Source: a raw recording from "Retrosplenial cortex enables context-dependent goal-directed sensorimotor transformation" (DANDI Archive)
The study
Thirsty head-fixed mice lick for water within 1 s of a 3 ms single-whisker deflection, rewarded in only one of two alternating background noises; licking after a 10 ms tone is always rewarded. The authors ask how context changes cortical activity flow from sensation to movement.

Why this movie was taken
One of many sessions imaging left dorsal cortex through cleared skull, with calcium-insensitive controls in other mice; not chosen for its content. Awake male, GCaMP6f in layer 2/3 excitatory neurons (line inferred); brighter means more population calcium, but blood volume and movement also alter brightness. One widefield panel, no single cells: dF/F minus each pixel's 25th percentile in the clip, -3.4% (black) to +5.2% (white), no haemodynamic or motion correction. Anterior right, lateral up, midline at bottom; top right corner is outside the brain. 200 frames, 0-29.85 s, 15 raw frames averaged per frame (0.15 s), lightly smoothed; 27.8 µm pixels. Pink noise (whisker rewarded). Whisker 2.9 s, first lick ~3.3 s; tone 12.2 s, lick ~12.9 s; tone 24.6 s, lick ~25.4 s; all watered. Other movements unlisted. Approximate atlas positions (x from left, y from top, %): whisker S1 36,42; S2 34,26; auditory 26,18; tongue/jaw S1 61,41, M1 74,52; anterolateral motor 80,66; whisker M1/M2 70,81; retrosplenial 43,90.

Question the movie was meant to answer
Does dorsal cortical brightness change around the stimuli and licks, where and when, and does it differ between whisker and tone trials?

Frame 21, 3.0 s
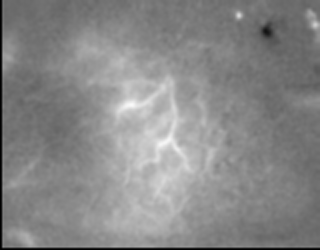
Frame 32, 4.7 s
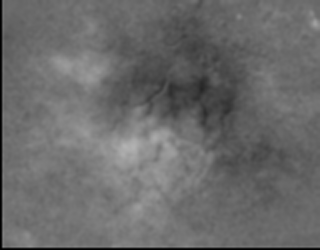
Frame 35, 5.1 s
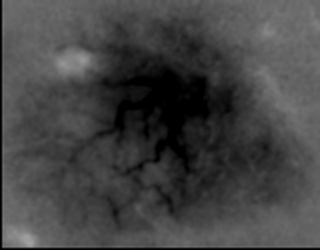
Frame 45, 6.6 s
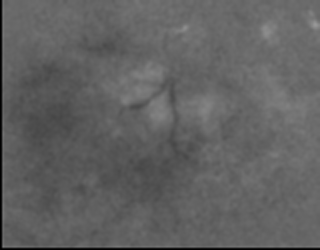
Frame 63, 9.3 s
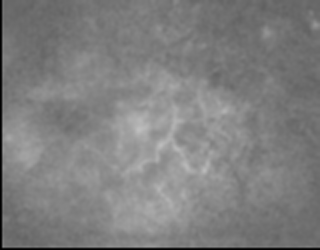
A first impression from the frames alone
Each large S1 burst moves the same way, from an anterolateral to a posteromedial focus. Seen: in all four large bursts the bright centre begins at or anterior to the fork and later lies posteromedial to it: 3.3 to 4.2 s, 12.3 to 12.8 s, 20.0 to 20.9 s, and most clearly 24.9 to 25.5 s. The order is the same after whisker, after tone and with no listed stimulus. Established: mouse forelimb S1 lies anterolateral to hindlimb and trunk S1. Inference: the sequence may be the somatotopic trace of one stereotyped body action, for example forelimbs then hindlimbs and trunk, made before licking and also spontaneously. The 'sensation to lick' activity would then contain a fixed postural programme. Unevenly timed blood filling could shift the apparent centre in the later frames, but the 24.9 to 25.5 s shift precedes arterial darkening.

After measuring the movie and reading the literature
Brain-surface glow lingers nearer the midline during licking
In three of three rewarded lick trials in one recording of one mouse, two neighbouring brain patches brightened together and the one nearer the midline stayed bright longer; the two bursts with no listed stimulus did not show the same clear shift, so a fixed body-movement programme is not shown.

Untested first: no limb video, limb map, blood correction or fast frames were available, so whether limbs moved in order cannot be decided here.

The first reader proposed that every large burst of brightness in limb cortex moves from an anterolateral to a posteromedial focus, after touch, tone or nothing, as the trace of one fixed body action. The shift is real in 3 of 3 rewarded lick bursts of this movie, 0.7-1.1 mm backward and toward the midline. It survives 36, 19 and 35 of 36 analysis settings, so the 12.2 s trial is fragile; sham times meet the rule in 3 of 43.

It does not hold for each burst. The unlisted burst at 20 s moves 0.4 mm and passes no setting; an equally large one at 22.5 s stays still. In the same mouse's other session 0 of 3 pass, including a lick, and in two other calcium mice 1 of 5 passes; a rewarded tone lick there ends posterolaterally. So neither spontaneous repetition nor generality across rewarded licks is supported.

Nor does the second site start later. In the lick bursts both reach half height within 0.05 s, in mixed order; the posteromedial site then falls 0.45-1.07 s later. The programme as proposed predicts ordered onsets. Frames of 0.15 s could hide a faster order.

Could the data handling produce this? Averaging 15 frames cannot create separate foci but hides fast timing; clipping flattens at most 2.4% of pixels; subtracting a clip percentile is constant in time. Uncorrected blood and motion could contribute: one calcium-insensitive mouse shows a raw decay lag of 0.62 s at a lick, its tissue brightens 1-2%, and it then darkens from the front. A second shows a weak shift in the same direction, with 0.28% peaks. Against a purely optical cause, the focal posteromedial contrast reaches 1.1-1.7% here and at most about 0.3% in those controls. Thirty seconds cannot show how often licks behave so.

The best account is two neighbouring limb/trunk domains activated together around a lick, one brief and one sustained, probably with continuing movement. Cause and body part are inferred: the paper's forepaw offset falls between the foci. The posteromedial site also brightens without reward in the other session, against a reward-specific signal.

The source passages read do not analyse this. Limb/trunk recruitment in a whisker-to-lick task is known (PMC8285666). What remains new is a difference in persistence, in three trials of one session.

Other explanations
1. Blood and movement artefact produces most of the shift: ~25%. For: GFP mouse PB201's first lick has a raw half-fall lag of 0.62 s (3.47 at A, 4.09 at P), inside the 0.45-1.07 s range of this movie's licks; its centre-of-mass lag is 0.29 s against 0.26-0.43 s here; licks brighten GFP tissue by 1.2-2.1%; darkening starts anteriorly at about 4.2 s; PB192's weak shift has the same direction. Against: no focal P patch in GFP, and the shift is complete about 0.6-0.75 s after onset, before strong darkening. Only two GFP movies were available. 
2. First reader's fixed forelimb-then-hindlimb/trunk programme, also spontaneous: ~5%. For: three similar lick shifts, and one unlisted burst in RD049. Against: no onset delay; 0 of 2 unlisted bursts here; 0 of 3 in the same mouse's other session. Its decisive tests, limb video and limb mapping, could not be run. 
3. Propagation from forelimb to trunk S1: ~5%. Against: no onset delay; faster spread is untestable at 0.15 s. 
4. Chance or choice of sites after looking: ~5%. Against: 3 of 43 sham onsets in this movie; sham rates are up to 10 of 60 in the same mouse's other session, without strong peaks.

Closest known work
Nearest: PMC8285666 (opened, passages): wide-field calcium imaging in a whisker-to-delayed-lick task; activity rises in motor areas, PPC and limb/trunk areas before the response. Same: limb/trunk recruitment with licking. Left as new: a brief anterolateral and a longer posteromedial focus with common onset, in three trials. 
PMC7332290 (opened, passages): tongue, whisker and hindlimb movement maps correlate with limb and facial cortex in head-fixed licking mice; zero-lag maps, no sequence in the passages read. 
PMC12119086 (opened, passages): GFP changes comparable to sensor changes, regionally uneven, and licking moves the brain; supports the artefact rival. 
PMC13326863 (opened, passages): spontaneous and tone-evoked whole-body twitches; auditory cortex only. 
PMC13313688 (source, opened, passages). 
PMC7026117 (not opened, abstract only): spontaneous limb and barrel motifs in voltage imaging.

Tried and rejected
Raw thresholded centroids: pulled to a midline flare near (160,228) and by decay. Raw peak and centre-of-mass lags: positive in main-movie bursts but matched by one GFP lick, so not specific. Whole-clip cross-correlation of local contrast: A leads P broadly (r about 0.39 at 0.45-0.9 s) here, nearly absent in the same mouse's other session, and broad slow peaks in GFP, so inconclusive. A first robustness script returned nothing and was rerun in a lighter form. Searches for a forelimb-to-hindlimb order during licking found none in the titles and openings returned.

